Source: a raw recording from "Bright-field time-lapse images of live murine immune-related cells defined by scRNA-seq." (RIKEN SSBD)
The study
The depositors filmed single live mouse cells, isolated each with an automated cell picker and profiled it by single-cell RNA sequencing, which assigned its type. One set covers three cell lines (T cell, leukemia, hematopoietic progenitor); another covers primary blood CD4+ T, CD8+ T and B cells.

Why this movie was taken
It is one of many recordings pairing a cell's label-free appearance over time with its sequencing-defined type. This cell was typed as the leukemia line; the file name suggests the three lines were imaged as a mixture. No treatment, stimulus or control is recorded; medium, temperature and substrate are unknown. Greyscale transmitted light, Nikon Ti2-E inverted microscope, 20x objective, one focal plane; brightness is optical contrast and depends on focus, not a reporter. 30 frames, 1 min apart, 0 to 29 min. The single panel is a 32 x 32 µm crop, enlarged 4x (bicubic) to 0.08 µm per pixel, so fine detail is limited; contrast is fixed and no frames were dropped or averaged. The crop appears re-centred on the cell in each frame (inferred), so travel across the dish cannot be read. No structures are labelled.

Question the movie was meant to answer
No specific question is stated for this file; what do the cell's outline, surface and internal texture look like over 29 min, and do they change? It was not chosen for any event and may be uneventful.

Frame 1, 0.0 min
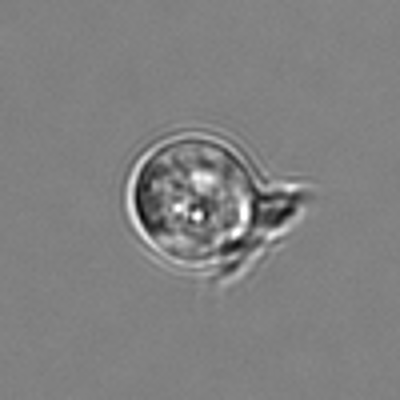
This is a single mouse leukemia-line cell, a blood-lineage cell that probably grows in suspension. Many such cells are mostly nucleus inside a thinner shell of cytoplasm, held round by a contractile actomyosin cortex under the plasma membrane. In migrating T cells, Rac-driven actin assembly pushes out the lamellipodium at the front, while the trailing uropod is a rear structure that depends on Rho signalling and on receptors linked to the cortex (PMC2808253); blebs form where pressure lifts the membrane off the cortex. No stimulus is recorded, so the movie tests what the cell does on its own over 29 minutes: whether its surface stays put or remodels, before sequencing gives its identity.

At the start the cell is polarized. The body is a smooth sphere about 10 µm across, as expected for a cortex under even tension, but one flank carries a fan of thin, folded membrane reaching about 4 to 5 µm out and continuing along the neighbouring edge of the body. Its pleated, angular shape suits an actin-supported ruffle or lamellipodium better than a rounded bleb. A trailing uropod or attached debris is also possible, and a single frame cannot decide between them. The continuous rim suggests an intact membrane. The mottled interior and small refractile spots are probably organelles, vesicles or lipid droplets; the nuclear boundary cannot be placed in this unlabelled view.

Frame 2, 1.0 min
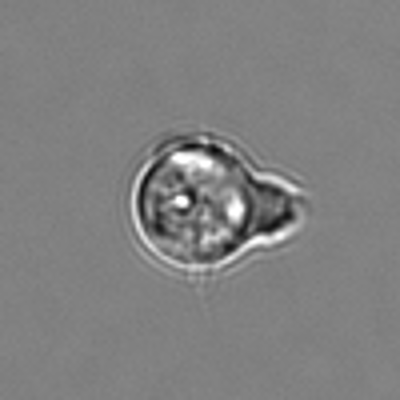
The cell has remodelled its protrusion within a minute, drawing the loose folds into one blunt, tapering lobe that still reaches about 4 µm from the body. The side fold along the neighbouring edge is gone, and the lobe's outline now runs smoothly into the body through a shallow neck. This speed and continuity make attached debris unlikely: it is living cytoplasm under the cell's own membrane. Actin disassembly in the folds plus myosin-driven cortical contraction would probably do this, but a fan turning relative to the focal plane could contribute. A leading pseudopod and a trailing uropod both remain possible, since travel cannot be read.

The cortex elsewhere stays round, though small bumps now roughen the edge a quarter-turn from the lobe, perhaps a new low ruffle. Inside, the refractile spots and bright patches have rearranged, consistent with organelle movement, cell rotation or a focus shift.

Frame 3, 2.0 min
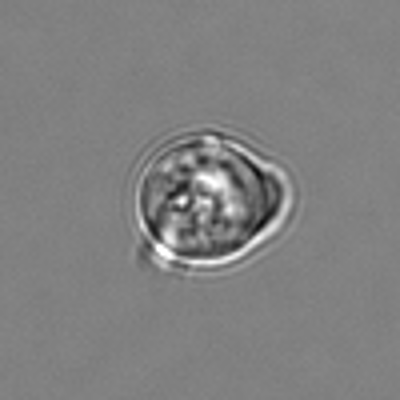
The cell is pulling its lobe back in. The projection has shortened from about 4 µm to a broad cap about 2 µm high, and the neck has nearly filled out, leaving an egg-shaped cell with a slightly wider body. A retraction of about 2 µm in a minute would fit actin support being lost at the tip while myosin tension in the cortex squeezes the lobe's cytoplasm back into the body. Tilting of the lobe out of the focal plane could exaggerate the shortening. A curved inner border still separates the cap from the granular interior, so the cap probably remains organelle-poor cytoplasm.

Surface activity has not stopped. A small fold or tuft now sits just outside the rim about 140° around the cortex from the cap. Faint fine projections showed at 1 min, but about 50° away, so this is probably a new ruffle, although those projections could have shifted along the surface. The small bump on the other flank persists. Protrusions at several sites suggest weak or unstable polarity.

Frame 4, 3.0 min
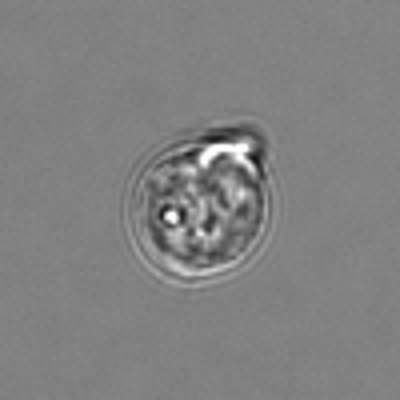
The cell has shifted its main surface activity to a new sector within a minute. The cap has been absorbed, leaving that flank nearly round, while a dense, folded crest about 5 µm wide and just under 2 µm high now sits between the cap's old site and the small bump on the neighbouring flank. Its strong contrast and angular tip suit stacked or upturned membrane, probably a ruffle built by local actin assembly as the old site lost support. The bump may have been its start, or the cap's remnant may have slid along the cortex.

In-plane rotation of the whole cell explains only part of this: the brightest refractile granule, if it is the same one, turned about 20° around the cell's centre while the protrusion moved about 60° in the same direction. Tumbling remains possible, since the granule and rim also changed focus. The tuft on the opposite flank is gone, leaving a smooth, granule-poor margin. This strengthens the case for short-lived, unstable polarity.

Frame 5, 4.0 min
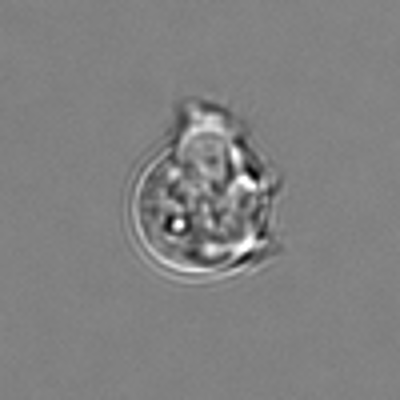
The cell has broken up its single crest and is now ruffling along roughly 40% of its circumference. At one end of this active sector, a crumpled projection about 4 µm wide rises about 3 µm from the body. Dense folds run down the adjoining flank to the far end, with two small pointed tips just past the rim. Such angular, multi-site membrane suits actin assembly starting at several cortical patches at once better than blebbing. The old crest may have split and spread sideways, or new ruffles may have formed as it collapsed.

Beneath the projection lies a smooth, rounded zone about 4 µm across with a curved border. It could be a bulge of organelle-poor cytoplasm, a cup between ruffles or an overlapping fold; one focal plane cannot separate these.

The opposite flank stays smooth. The refractile granule has moved about 1 µm, drifting a further 25° or so around the cell, but activity spread both ways from the old crest, which in-plane rotation cannot explain. Single protrusions are short-lived, but the cell may hold a broader active side.

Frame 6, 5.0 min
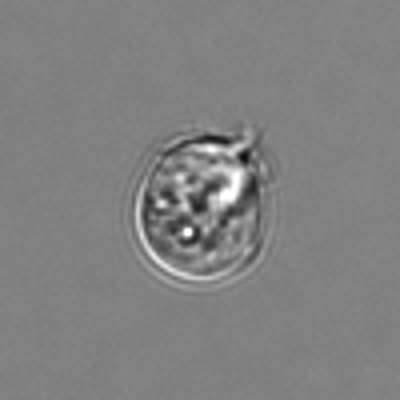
The cell has drawn in most of its ruffles, so the active sector has shrunk to one small focus within a minute. The crumpled projection is gone, leaving a slightly oval body about 10 by 11 µm with a thick, high-contrast band along that edge, probably membrane folding back onto the cortex. The folds and pointed tip at the far end of the sector have also vanished, and only faint fine projections remain beside the focus. Losing several sites together would fit a cell-wide drop in actin assembly or a rise in cortical tension, although some folds may have moved out of focus.

What remains is a pointed tuft about 2 µm high, between the projection's old site and the adjoining flank. A strong bright patch just inside it may be a ruffle lying over the cell's face or gathered cytoplasm. The smooth rounded zone disappeared without leaving a clear vacuole, favouring a transient bulge or fold over fluid uptake.

The opposite margin is still smooth, which would fit a persistent active side whose ruffling rises and falls. The refractile granule, if the same one, has drifted about 65° around the cell since 1 min, roughly as far and in the same direction as the main protrusion since then, so slow rotation may underlie part of the site's overall shift.

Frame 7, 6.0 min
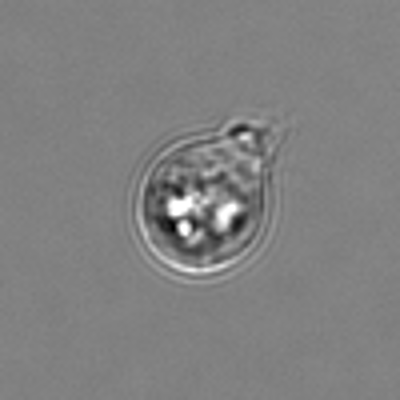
The cell has concentrated its protrusion at one site and become pear-shaped. The tuft left at 5 min has grown where it stood into a blunt knob on a base about 4 µm wide, rising 2 to 3 µm from the body, with thin, faint membrane trailing to about 4 µm. The body tapers into it and the adjoining flank has straightened, so underlying cytoplasm is probably being drawn or pushed in along with the membrane. Renewed actin assembly at the surviving focus would fit, although the rounded knob could be partly a pressure-driven bleb. Leading pseudopod and uropod remain possible.

The thick folded band on the other side of the knob has smoothed into a thin rim, as if its slack membrane had been absorbed or pulled toward the protrusion.

Strong refractile patches now lie mainly in the half away from the knob, while the cytoplasm near it looks finer and weaker in contrast. Organelles may have moved back, but a focus change or tilt could also produce this. The opposite margin remains smooth, further supporting a persistent active side.

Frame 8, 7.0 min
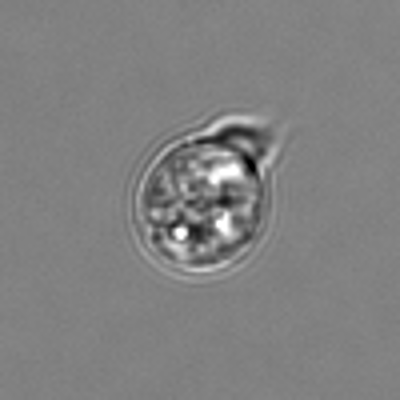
The cell is keeping its protrusion at the same site for a third frame and spreading it. The blunt knob has opened into a flared skirt on a base about 6 µm wide, with thin, faint edges still reaching roughly 4 µm out. This shape favours a folded, actin-supported ruffle over the pressure-driven bleb I allowed at 6 min. Actin assembly has probably spread sideways along the cortex, although a knob turning or changing focus could also look broader. The opening fan, lobe and cap (0 to 2 min) also shared one site, but they were shrinking, whereas this protrusion has grown.

The body beneath has rounded up to about 10 µm, and a sharp curved border now separates its granular contents from the smoother skirt. Cortical tension may have restored the sphere, leaving mostly membrane and organelle-poor cytoplasm in the protrusion.

A strong refractile patch now lies just inside the skirt's base, so the earlier hint of organelles moving to the rear did not persist; focus or tilt may explain both patterns. The compact granule on the far side moved only 0.5 to 0.7 µm and kept its angle around the cell, and the opposite margin stayed smooth, so in-plane rotation in this interval is unlikely.

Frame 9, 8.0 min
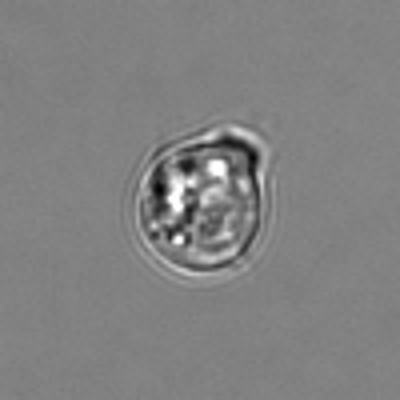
The cell is drawing its skirt back in without abandoning the site. The faint edges that reached about 4 µm are gone, leaving a blunt, two-cornered cap 1 to 2 µm high on a base still 5 to 6 µm wide. The sharp border that crossed its base has also disappeared, so the cap now merges with the body and the adjoining flank has straightened. Actin support was probably lost at the outer edges while cortical tension pulled the slack membrane down over the cytoplasm; thin edges leaving focus could exaggerate this.

Inside, strong refractile patches now lie mainly to one side of the cell, beside a smoother, rounded zone about 5 µm across. This could be the nucleus with organelles crowded next to it, but without a label that is a guess. The compact granule moved only about 0.6 µm, so in-plane rotation is still unlikely, although tilt or a focus change could explain the new texture.

The site has now lasted four frames, longer than the shape of any protrusion there, and the opposite margin remains smooth.

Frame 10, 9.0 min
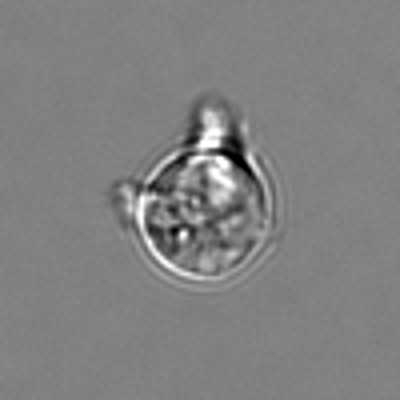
The cell has reversed its retraction and pushed out two projections within a minute. The low cap has given way to a blunt column 4 to 5 µm long on a base nearly 5 µm wide, centred about 30° along the cortex from the cap's centre, with a thin spike left near the old outer corner. A second, fainter tuft, about 2 µm high and 4 µm wide, has appeared a quarter-turn away on a flank that was smooth at 8 min. Actin assembly probably restarted beside the old site and at a new patch, so the single focus I was following has weakened. A blunt, pressure-driven bulge is possible for the column, and both projections may partly have tilted into view, since they look blurred beside the sharp rim.

The body is a sphere again, about 10.5 µm across, so cortical tension holds elsewhere. The granule's small shift runs opposite to the column's, arguing against in-plane rotation. The strong patches have dispersed and the smooth 5 µm zone is no longer distinct, so my nucleus guess gains no support.

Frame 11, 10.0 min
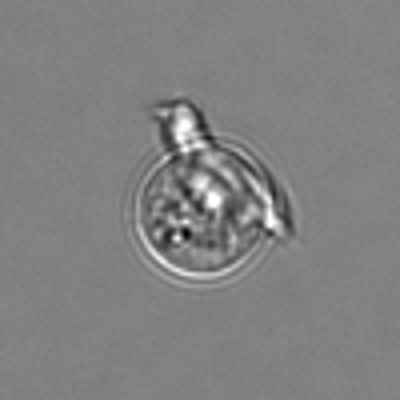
The cell is keeping its column and starting a second protrusive front along the neighbouring flank. The column, still about 4 µm tall, has narrowed to a base of about 4 µm, shifted some 20 to 25° around the cortex and gained a bent, pointed tip. It is now as sharp as the rim, so it is a real side projection. The angular tip suits actin-supported membrane, although pressure could still help fill the shaft.

On the other side of the column, a folded band runs about 8 µm along the flank and ends in a point nearly 2 µm beyond the rim. Parallel streaks just inside are probably folds lying over the cell's face. New actin assembly could build this ruffle, or the spike seen at 9 min could have spread sideways.

The tuft on the far flank is gone, retracted or out of focus. Column and fold extend in opposite directions while the compact granule moves only about 0.4 µm, so simple in-plane rotation does not explain this. The margin away from both stays smooth.

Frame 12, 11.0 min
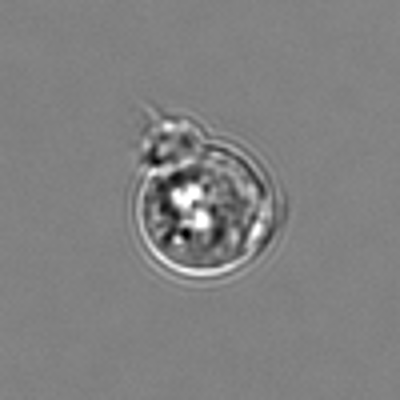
The cell is retracting on both fronts without giving up the column's site. The column has collapsed from about 4 µm to a rounded, mottled knob about 2.5 µm beyond the body, on a base nearly 5 µm wide and about 10° farther around the cortex. Its actin support probably weakened while cortical tension pulled the membrane into folds, although a column tipping over would look similar. A thin straight spike about 2 µm long now extends from the knob, near where the bent tip was. It could be an actin-bundled filopodium or a retraction fibre left as the tip withdrew.

Along the neighbouring flank, the fold has flattened into a thin band against the rim and its point is gone, leaving a low thickening at the far end.

Two strong refractile patches inside, if they are the same pair, have shifted together by 1.5 to 2 µm while the compact granule stayed nearly in place. Organelle movement, folds sliding over the cell's face or tilt could explain this; simple in-plane rotation could not.

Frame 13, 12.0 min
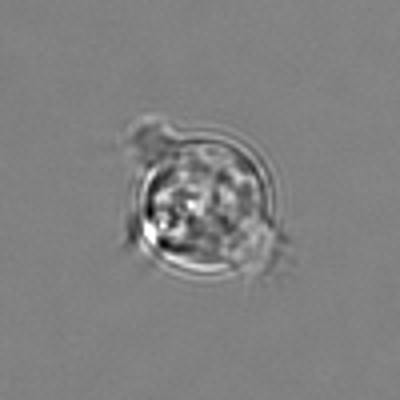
The cell has regrown its two fronts on nearly opposite sides, while the flank between them has rounded off. The mottled knob has become a smoother, fainter lobe reaching about 3 µm, on a neck roughly 1 µm narrower and some 10° farther around the cortex. Its spike is gone or out of focus, so filopodium versus retraction fibre stays unresolved. The low thickening at the far end of the old fold has opened into a crumpled patch 3 to 4 µm wide, with fine projections 1 to 2 µm past the rim. Actin assembly probably resumed there while the fold between was absorbed. The two sites moved apart, which in-plane rotation cannot explain, although tilt remains possible.

A small tab and intense patch also mark the margin near the granule's old position, weakening my case for a lasting quiet side. The paired central patches have largely vanished, fitting surface folds or a focus change better than stable organelles. The granule can no longer be identified confidently.

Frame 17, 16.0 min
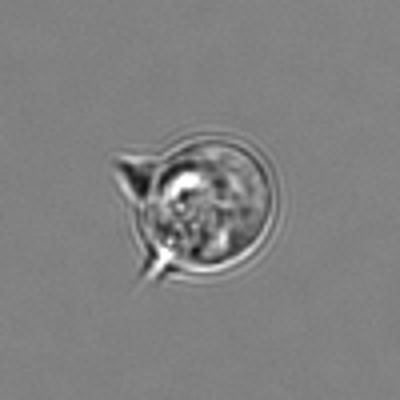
The cell has wiped out its old fronts and built a new active side. By 13 min the lobe, crumpled patch and small tab had all gone, leaving a nearly round cell with one slightly pointed flank. As at 5 min, this suits a cell-wide loss of actin support against cortical tension, though tumbling could have turned some membrane out of view.

Recovery was just as quick. At 14 min a fan reached 4 to 5 µm from that flank; at 15 min a finger about 1 µm thick stood roughly 30° around the cortex, and by 16 min a broad triangular sheet stood 20° farther on. The finger may have been a sheet seen edge-on. A small tuft on the other side has sharpened into a spike 2 to 3 µm long, with a refractile patch at its base. The two sites moved apart, so in-plane rotation cannot explain them; actin assembly probably split between diverging patches.

The spike stands on the margin I once called lastingly quiet, so that idea was wrong: the cell's active side can relocate.

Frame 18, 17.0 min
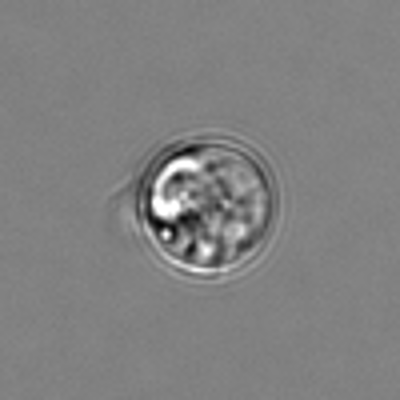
The cell has lost both side projections within a minute and returned to a sphere about 10 µm across, its second near-complete rounding after 13 min; at 5 min a pointed tuft and an oval body had remained. The triangular sheet and the spike are gone from the rim. Only a faint, pointed veil remains between their old sites, reaching about 2.5 µm out and too weak in contrast to be in sharp focus. Loss of actin support against steady cortical tension would explain the smooth outline.

Not all of the membrane need have been absorbed, though. A strongly refractile C-shaped band, about 4 µm across, now curves just inside this flank, where a shorter patch lay at 16 min. It is probably a ruffle folded over the cell's upper or lower face, so activity may have moved out of the side view rather than stopped. A cup-shaped ruffle or gathered organelles could look similar, and no closed vacuole is clear.

A small granule near the spike's old base, if the same one, moved under 1 µm, giving little sign of large in-plane rotation; tilt remains possible.

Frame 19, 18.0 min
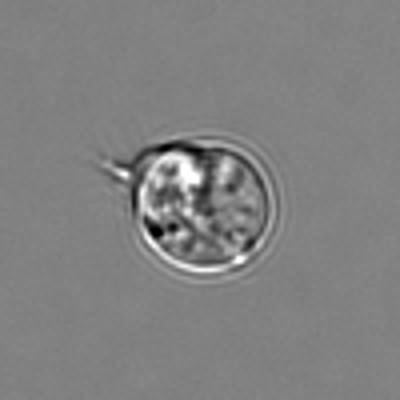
The cell has ended its rounding and pushed out again from the flank where the faint veil stood at 17 min. A sharp, tapering spike about 1 µm wide at its base now reaches nearly 3 µm out, with a fainter tip near 4 µm, about 30° around the cortex from the veil's centre and close to where the triangular sheet stood at 16 min. Actin assembly probably restarted there, or the existing veil was gathered, folded or turned edge-on into the spike.

Beside it, the body has swollen into a smooth, low shoulder about 7 µm wide and under 1 µm high, with a thin, organelle-poor rim outside the granular interior. That roundness fits a shallow pressure-driven bulge better than most earlier protrusions, but an actin-filled lobe remains possible.

The C-shaped band has thinned along the flank and lost its strong lower end, leaving a bright patch nearer the shoulder. This favours a shifting surface fold over a stable vacuole. The small granule is no longer recognizable, so tilt or a focus change could contribute. The opposite side stays smooth.

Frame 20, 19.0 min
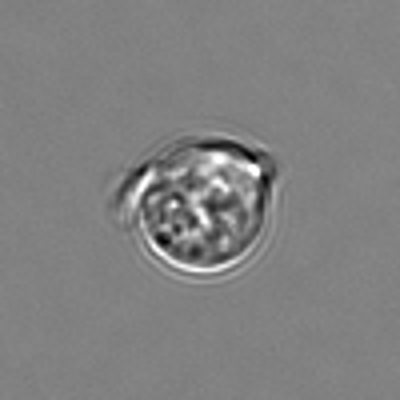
The cell has spread its activity into two fronts about 130° apart. The narrow spike has become a curved flap 4 to 5 µm long, lying close to the flank at nearly the same site and reaching about 2 µm out. Sideways actin assembly could have broadened the spike into a sheet, or a sheet seen edge-on at 18 min may have turned and folded toward the cortex.

The smooth shoulder beside it has flattened, while a thick folded band now lies about 50° farther around, ending in a blunt corner just over 1 µm high, with a refractile patch at its base. The bulge may have travelled along the cortex, or a new ruffle may have formed as it collapsed. The angular corner favours actin-supported folding here over simple pressure-driven swelling.

A pair of dark granules, apparently the same ones, moved only about 0.5 to 1 µm, so the diverging fronts are not simple in-plane rotation. The old bright patch has broken up, further evidence for shifting surface folds, though tilt could contribute.

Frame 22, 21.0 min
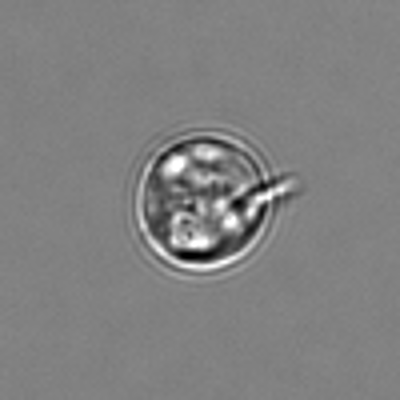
The cell has drawn in both fronts and then pushed out a single narrow projection. By 20 min the curved flap was gone and the folded band had sunk to a low, faceted edge, leaving the cell as near to a plain sphere as at 13 min. Faint fine projections beyond its corner already marked the next site. By 21 min the body is a sphere about 10 µm across, with a straight process roughly 1 to 1.5 µm thick reaching about 3 µm past the rim there, some 15 to 20° from the old corner. Actin assembly probably persisted at this patch while cortical tension absorbed the rest.

The process continues about 3 µm inward over the granular body, so it is probably rooted on the upper or lower face. It may be a folded or edge-on sheet rather than a rod, and too thick for a single filopodium.

The dark granules held their place to 20 min but cannot be followed now, and the rim has become uniformly bright. Tilt or a focus change probably contributed, so the inner rearrangement need not be organelle transport.

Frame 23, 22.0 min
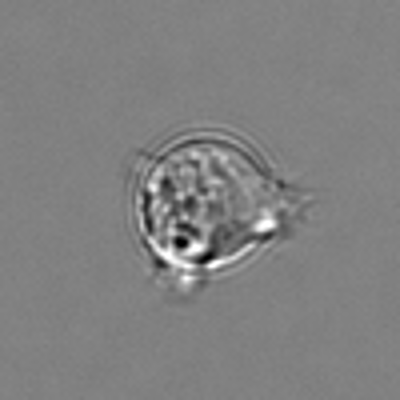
The cell has broadened its narrow process into a whole-flank protrusion and become pear-shaped, much as at 6 min. Near the process's site, both adjoining flanks have straightened into a blunt cone about 5 µm wide at its end, with thin, faint membrane reaching 3 to 4 µm past the old rim. Actin assembly probably spread sideways there while cytoplasm was drawn or pushed in behind it. A sheet turning from edge-on to face-on could explain the broadening of the process, but less easily the reshaped body.

The cytoplasm toward the cone looks fine and weak in contrast, while coarser granules lie mainly in the opposite half. This pattern also accompanied the 6 min pear, so organelles may be excluded from the protruding end, although the focus has changed again.

A second tuft, about 4 µm wide and 2 to 2.5 µm high, has appeared roughly 100° around the cortex. The dark, bright-edged spot just inside it could be a fold's root, a granule or a small vacuole.

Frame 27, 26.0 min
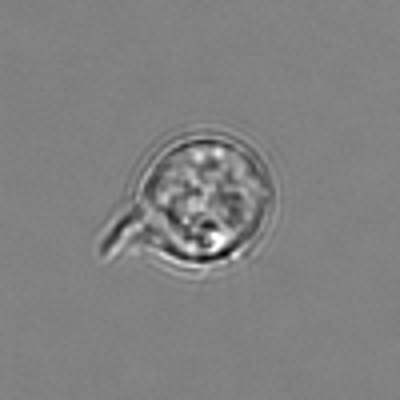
The cell has shifted its activity from one flank to the other, passing through a two-ended state. By 23 min the broad cone had shrunk to a blunt cap, and the second tuft had given way to one about 60° farther around the cortex. At 24 min this new site was a tapering cone reaching about 4 µm, nearly opposite a thin 3 µm spike at the old cone. At 25 min both ends had drawn in, the new cone by about 1 µm. The spike then disappeared, while the new site extended again, leaving a sphere with a single process about 5 µm long and 1 to 1.5 µm thick, beside a low fold. Actin assembly probably restarted at one pole while cortical tension absorbed the other; competition for actin or membrane is possible. The process may be a sheet seen edge-on, and uropod remains an option.

The dark, bright-edged spot moved under 1 µm through 24 min while the tuft site shifted, so a fold's root now looks less likely than a granule or small vacuole. It cannot be followed confidently afterwards, perhaps because of tilt or focus. At 23 and 24 min the strongest internal contrast lay beside the new cone's base, the reverse of the 22 min pear, which weakens the idea that organelles are kept out of the protruding end.

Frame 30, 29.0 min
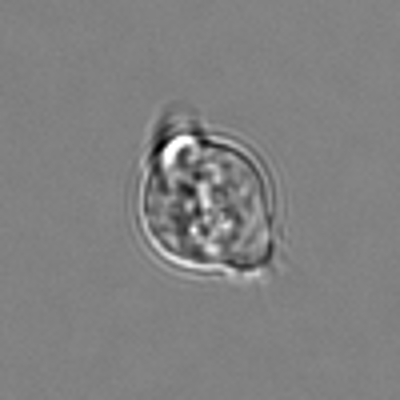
The cell has moved its activity twice, retracting the old front as a new one emerged. By 27 min the long process had collapsed into a low cap at its base, while a blurred, folded projection rose roughly 110° around the cortex. By 28 min the cap was absorbed and the projection was a sharp, flared sheet reaching 4 to 5 µm. Now the sheet is a blunt cap with fine remnants, and a blurred lobe reaches about 3 µm from nearly the opposite pole. The retreating sites held their positions, so in-plane rotation cannot explain the switches. Actin assembly probably restarts elsewhere as tension absorbs the old front.

Each new front appeared near a strong refractile patch visible one minute earlier (26 and 28 min). Some protrusions may therefore begin as folds on an out-of-focus face, then spread to the side; tilt could look similar. The link is loose, because equally strong patches at 13 and 20 min were not followed by a front beside them in the next minute. Such rapid turnover weakens a stable uropod. With its rim still continuous, the cell ends the movie active, apparently intact and without lasting polarity.

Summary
This leukemia-line cell keeps a round body about 10 µm across while its surface continually pushes out and withdraws membrane, with no recorded stimulus. Local actin assembly probably builds the folded fans and sheets, and myosin-driven tension probably reabsorbs them, though neither was labelled. The cell began with a fan reaching 4 to 5 µm (0 min), drew it in at the same site by 2 to 3 min, and ruffled along about 40% of its circumference at 4 min. One site then persisted from about 5 to 8 min while its protrusion changed shape, and from 9 to 12 min the main column crept some 50° around the cortex as a second, and at 12 min a third, site joined it. The cell nearly rounded up at 13, 17 and 20 min (a faint veil remained at 17), each time protruding again within 1 min. Later fronts included a spike beside a smooth shoulder (18 min), a pear shape (22 min) and nearly opposite projections (24 and 29 min). The rim stayed continuous, so the cell was apparently intact and active throughout.

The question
The movie answers the outline and surface parts clearly, and the internal part only partly. The outline is a near-sphere that repeatedly becomes egg- or pear-shaped (2, 6, 22 min). The surface changes within single 1 min intervals: fan (0 min), small tuft (5 min), column plus flank fold (10 min), spike (18 min), cap and opposite lobe (29 min). The interior stays granular and refractile, but its pattern changes with focus and tilt, so organelle movement cannot be separated from folds over the cell's face, and the nucleus was never placed. One granule drifted about 65° around the cell from 1 to 5 min and then kept its angle to 11 min, so slow rotation may account for part of the early shift in the active site but not for the faster jumps. Travel cannot be read. In three other recordings of the line, two cells ruffle as quickly but keep one rounded knob, perhaps a uropod or an attached body, at one pole in all 30 frames; the third is smooth and round until about 17 min, then elongates. Fast ruffling is therefore not unique to this cell, while its lack of a fixed pole may not be typical.

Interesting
1. The cell's active side lasts minutes, then relocates. One site outlived several protrusion shapes (0 to 2 min, and 5 to 8 min), yet later fronts arose elsewhere as old ones shrank (24 to 29 min). Over the whole movie, the pattern of active sites resembled itself for about 2 min (correlation 0.40 at 1 min, 0.27 at 2 min) and not by 3 min (0.07). This could reflect competition for actin or membrane; in neutrophils, membrane tension lets sites of actin assembly inhibit one another (PMC4900667). Turnover is certain, competition a guess. Test: volumetric imaging of F-actin and active Rac, with Arp2/3 inhibition.

2. Strong refractile patches tend to lie near protrusions. A front stood within 35° of the patch one minute later in 11 of 20 cases, against about 6 expected by chance, but also one minute earlier in 8 of 20. Patches may be folds on the upper or lower face that accompany protrusions; whether they come first is unresolved, and tilt could look similar. Confidence is low. Test: fast 3D membrane imaging, with a fluid dye to check for macropinocytosis.

3. Coarse granules lay away from the protruding end in both pear shapes (6 and 22 min), but this is not a rule: internal contrast was stronger on the protruding side at 15 to 18 and 23 to 27 min. Exclusion of organelles by dense actin is therefore weakly supported at best, and some of the contrast may be surface folds. Test: label organelles, nucleus and actin together, and compare many cells.

